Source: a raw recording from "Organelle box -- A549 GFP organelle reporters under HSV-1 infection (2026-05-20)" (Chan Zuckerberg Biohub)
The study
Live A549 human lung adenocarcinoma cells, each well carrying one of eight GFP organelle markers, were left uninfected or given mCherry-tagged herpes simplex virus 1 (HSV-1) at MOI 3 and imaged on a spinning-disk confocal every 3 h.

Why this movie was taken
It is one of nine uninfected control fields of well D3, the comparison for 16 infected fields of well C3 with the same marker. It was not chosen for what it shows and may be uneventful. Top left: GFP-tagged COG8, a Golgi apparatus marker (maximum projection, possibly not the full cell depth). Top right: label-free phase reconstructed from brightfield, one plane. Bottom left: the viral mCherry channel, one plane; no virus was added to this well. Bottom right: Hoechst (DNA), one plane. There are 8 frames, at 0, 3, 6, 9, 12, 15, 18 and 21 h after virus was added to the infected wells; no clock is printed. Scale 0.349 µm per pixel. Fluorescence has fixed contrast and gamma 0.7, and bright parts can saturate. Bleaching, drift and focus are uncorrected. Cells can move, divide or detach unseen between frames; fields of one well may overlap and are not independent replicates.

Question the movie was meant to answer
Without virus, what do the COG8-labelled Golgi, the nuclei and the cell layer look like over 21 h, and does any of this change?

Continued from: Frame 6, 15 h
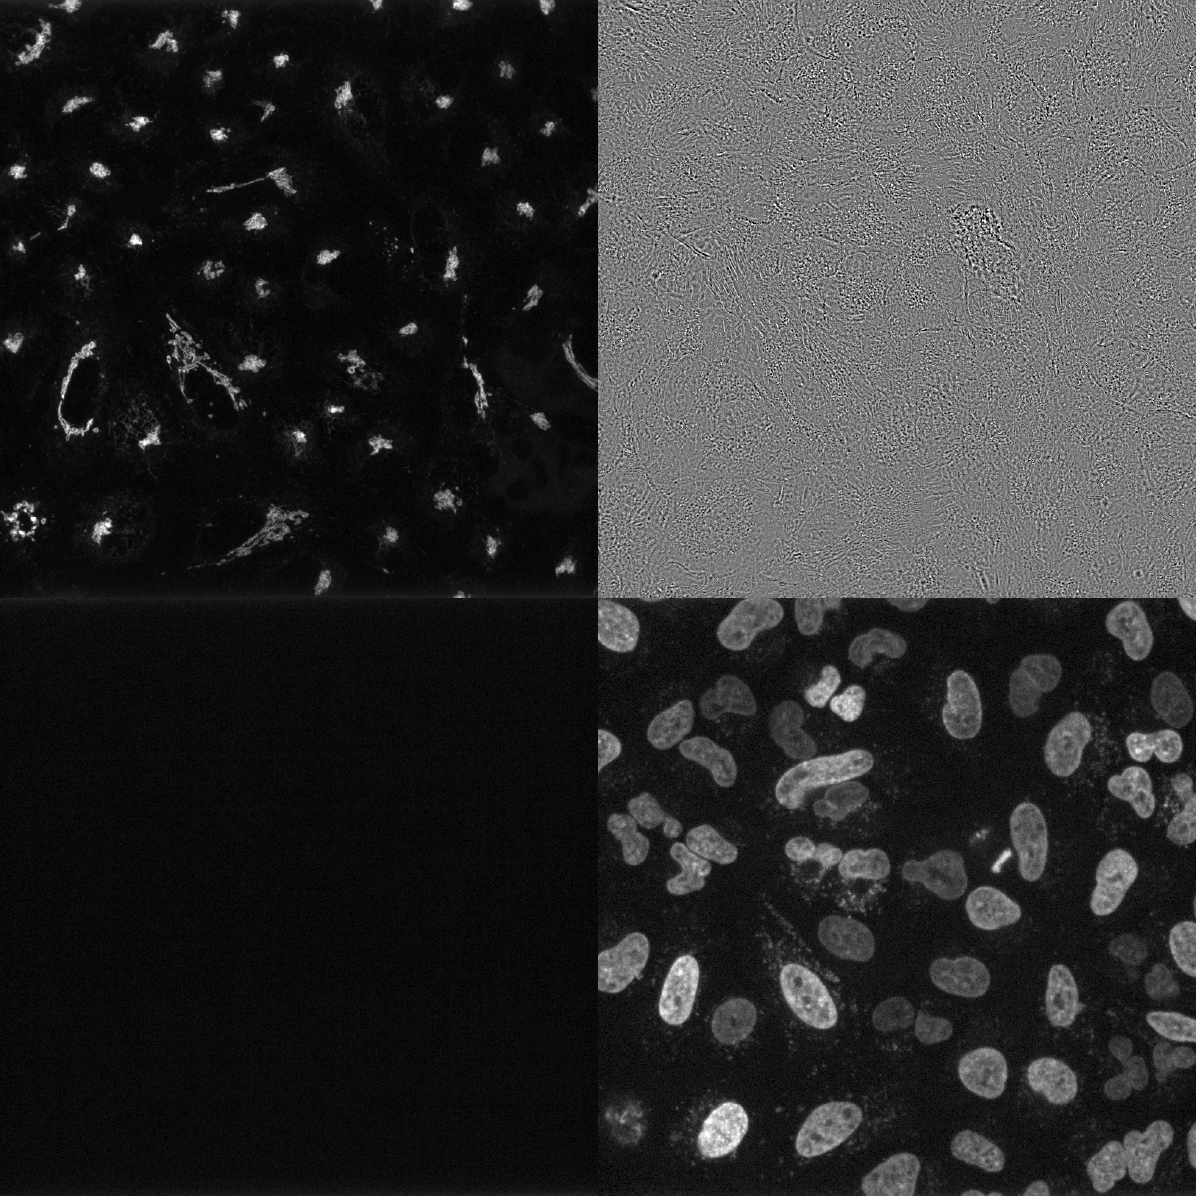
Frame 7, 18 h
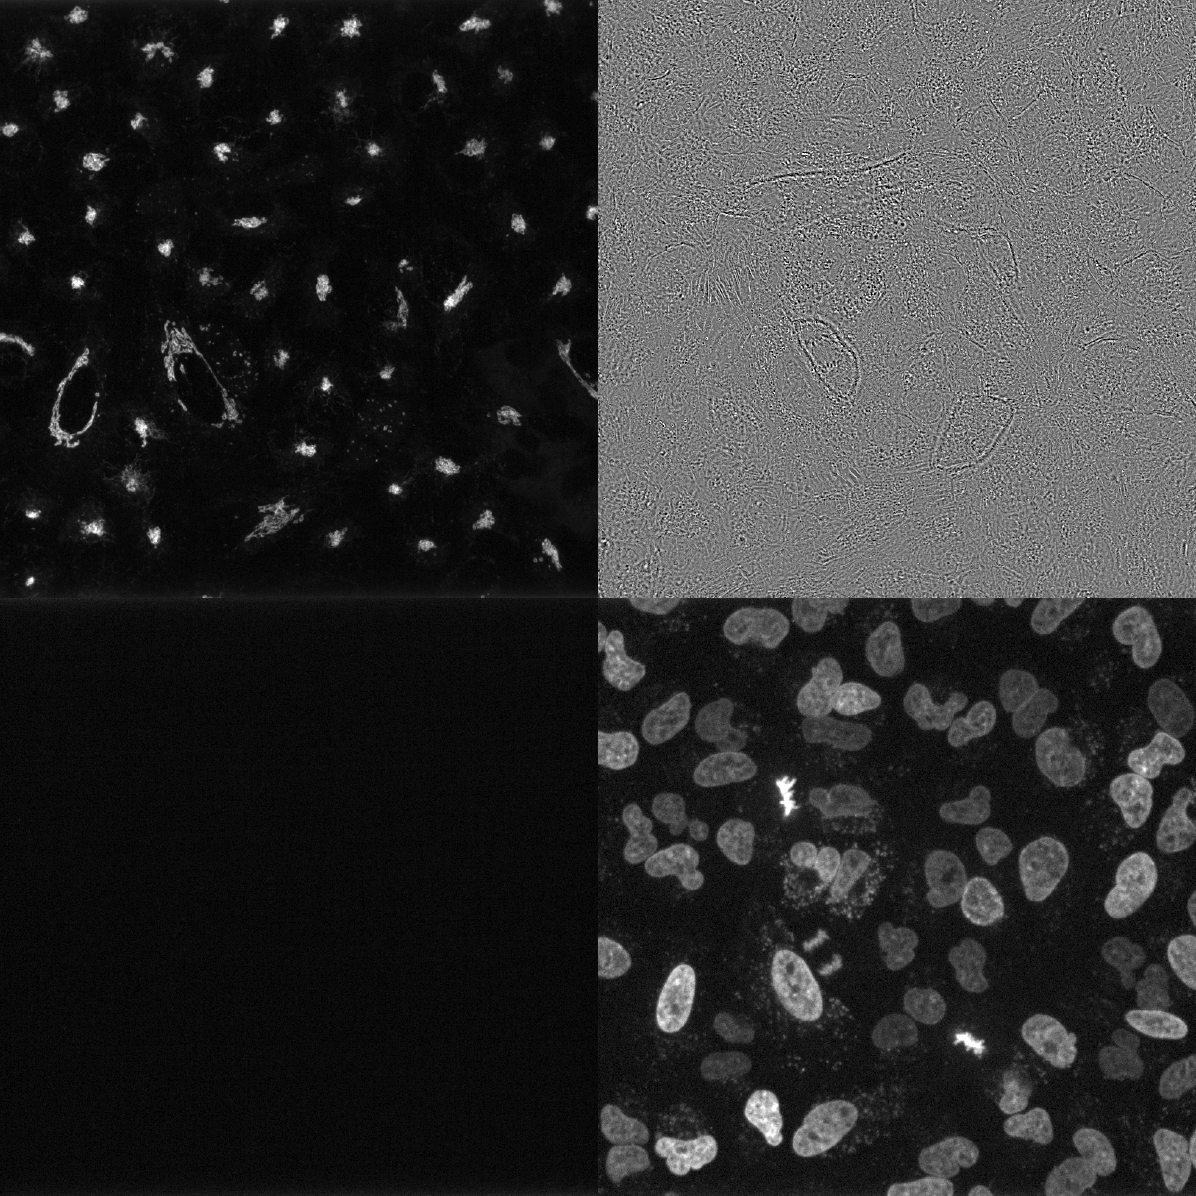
The sheet's burst of division continues, now showing several mitotic stages at once. Two cells hold dense, ragged chromatin plates, fitting metaphase seen edge-on. A third, beside the large nucleus flanked by a branched Golgi ribbon, has two parallel chromatin bars, clear anaphase or early telophase. In all three, compact COG8 clusters have given way to scattered puncta, faintest in the upper metaphase cell. That cell has probably replaced the long-nucleus cell, whose ribbon is gone. In other work, CDK1 phosphorylates golgins and GRASP proteins at mitotic onset and the stacks come apart (PMC9263219); nothing here reports kinase activity.

Reassembly is also evident: where the 15 h mitotic cell was, two small nuclei now have small COG8 clusters, supporting division. The lower-left broken-ring cell is likewise two nuclei with separate clusters, and several other cells have become pairs, including the cell with the brightest nucleus at lower left.

Three large, undivided nuclei keep extended Golgi: one loop persists, a second cell's branched ribbon now flanks its nucleus more fully, and the lower-centre cell keeps a branched fan at one side. COG8-faint cells persist, and mCherry stays at background.

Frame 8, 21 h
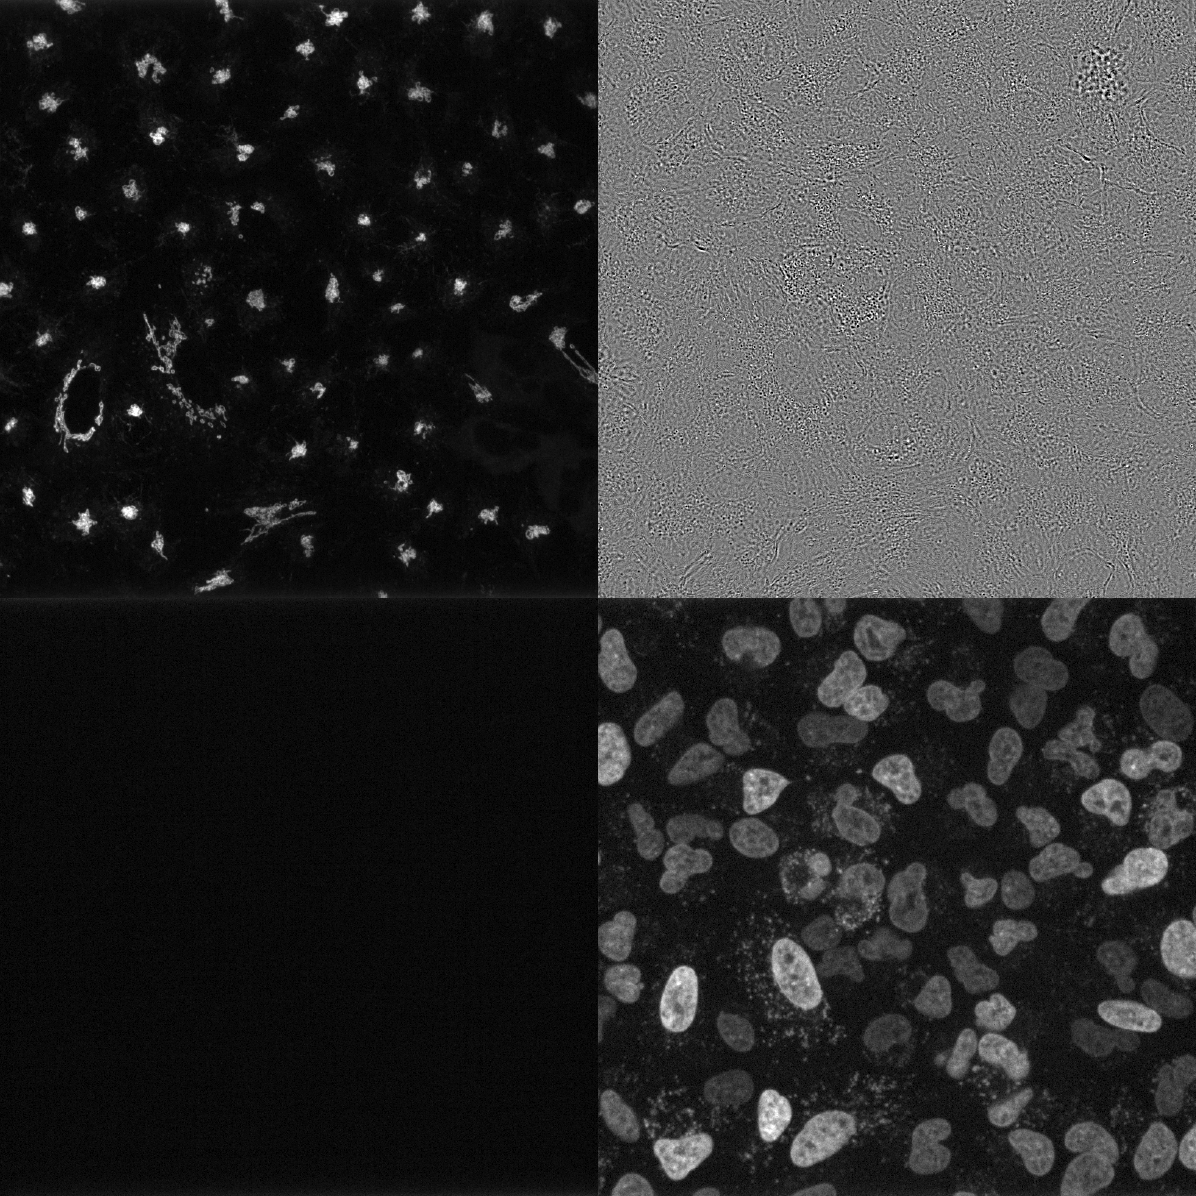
The sheet has completed the divisions caught at 18 h. Both metaphase plates and the anaphase pair are gone, rounded outlines have flattened, and interphase nuclei with mostly compact COG8 clusters occupy those areas, so daughters exit mitosis and regather Golgi membranes within 3 h. The upper metaphase cell probably produced the two bright nuclei now well apart. One tapers to a point toward its likely sister, with a Hoechst-positive dot just ahead of the tip, perhaps the remnant of a chromatin bridge. Two faint nuclei replace the anaphase bars; crowding obscures the lower cell's daughters. Toward the upper right, one nucleus with one Golgi has become two ragged nuclei with two Golgi clusters, a division that fell between frames.

Golgi shape also changes without division. The branched ribbon flanking one large nucleus has loosened into a branched network above and a string of beads below, while its left neighbour's loop has become a fuller, beaded ring. Neither nucleus is condensed, so G2 unlinking or stress is possible. Hoechst puncta around the first cell have increased, perhaps dye in lysosomes.

A coarsely granular body about 17 µm across at upper right has neither a nucleus in the DNA plane nor a clear Golgi. It could be a dying cell or debris on the sheet, or a rounded cell above the DNA plane, since a mitotic cell at 15 h also looked granular. COG8-faint cells persist and mCherry stays at background: this uninfected baseline is a crowding, dividing sheet with mostly compact Golgi.

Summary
These A549 cells keep their Golgi as a juxtanuclear ribbon or cluster while the sheet closes its gaps and multiplies. COG8, part of a vesicle tether, marks those membranes. In other work, microtubules and dynein gather them, and mitotic kinases such as CDK1 help disperse them so daughters can share them (PMC9263219).

At 0 h most Golgi were compact, and the sheet had one large gap (about 1,600 µm²) and one small one. The small gap closed by 3 h; the large one shrank to about 440 µm² by 3 h and closed by 6 h, probably mostly by spreading and migration. Probable divisions appeared from 3 h and became frequent at 12-21 h, raising the nuclei in the field from about 40 to roughly 80 (migration may contribute). Dense, ragged or bar-shaped chromatin accompanied dispersed COG8 signal at 0, 6, 15 and 18 h. By the next frames, nuclei in those areas mostly had small, compact Golgi, implying reassembly within 3 h. A typical Golgi cluster shrank from about 26 to 15 µm² as cells divided, although COG8 also dimmed, perhaps partly by bleaching. A few large, undivided nuclei kept extended, changing Golgi through 21 h.

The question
Without virus, most interphase Golgi remain compact, but the layer is not static. Gaps close (0-6 h), nuclei become more numerous and crowded, and Golgi clusters become more numerous and smaller (0 versus 21 h). Golgi membranes disperse around mitosis (0, 6, 15 and 18 h), and some interphase Golgi become arcs, loops or beads (3-21 h). mCherry stays at background throughout.

The movie answers this clearly for the field's overall appearance, but only partly for individual cells, because the 3 h spacing leaves lineages and mitotic duration uncertain. A second control field with no detected overlap also filled, from about 30 to 70 nuclei, with mCherry at background; another control field covers about two thirds of this one and is no replicate. In the one infected field examined, nuclei stayed near 45, mCherry appeared by 6 h and COG8 was broken into scattered fragments across most of the layer by 12 h. Dispersed or ring-shaped Golgi and lobed nuclei in single cells therefore cannot signify infection; loss of compact Golgi across the layer together with mCherry is what the control lacks.

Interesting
1. Three nuclei at left and lower centre appear undivided throughout. Two have extended Golgi from 0 h and the third from 3 h. Their areas stay near 250-350 µm² while the median nucleus shrinks from about 205 to 150 µm², so they stand out partly because their neighbours divide. They could be polyploid, G2-arrested or senescent cells; a damage response can also disperse Golgi (PMC4595774). Persistence is fairly certain, its cause speculative. Test with FUCCI, DNA content, γH2AX and p21, with faster imaging.

2. Two COG8-faint cells apparently divide by 12 h into daughters that remain faint, with diffuse signal. This suggests heritable low expression or poor membrane recruitment. Persistence is clear, ancestry moderately certain. Test by lineage tracking, anti-GFP, endogenous COG8 and another Golgi marker.

3. Hoechst puncta outside nuclei rise several-fold by 21 h, while many new daughters have lobed nuclei and one tapers as if after a chromatin bridge. Puncta may be dye in lysosomes; lobing may be normal re-formation after mitosis, or a dye or light effect on segregation. In other work, Hoechst slows proliferation above a low dose (PMC11468280), and a related far-red Hoechst dye causes light-dependent anaphase bridges (PMC10509460); the dose here is unknown. The puncta increase is fairly certain, any link to lobing weak. Test LysoTracker overlap, lamin staining, and dye-free or low-light controls.

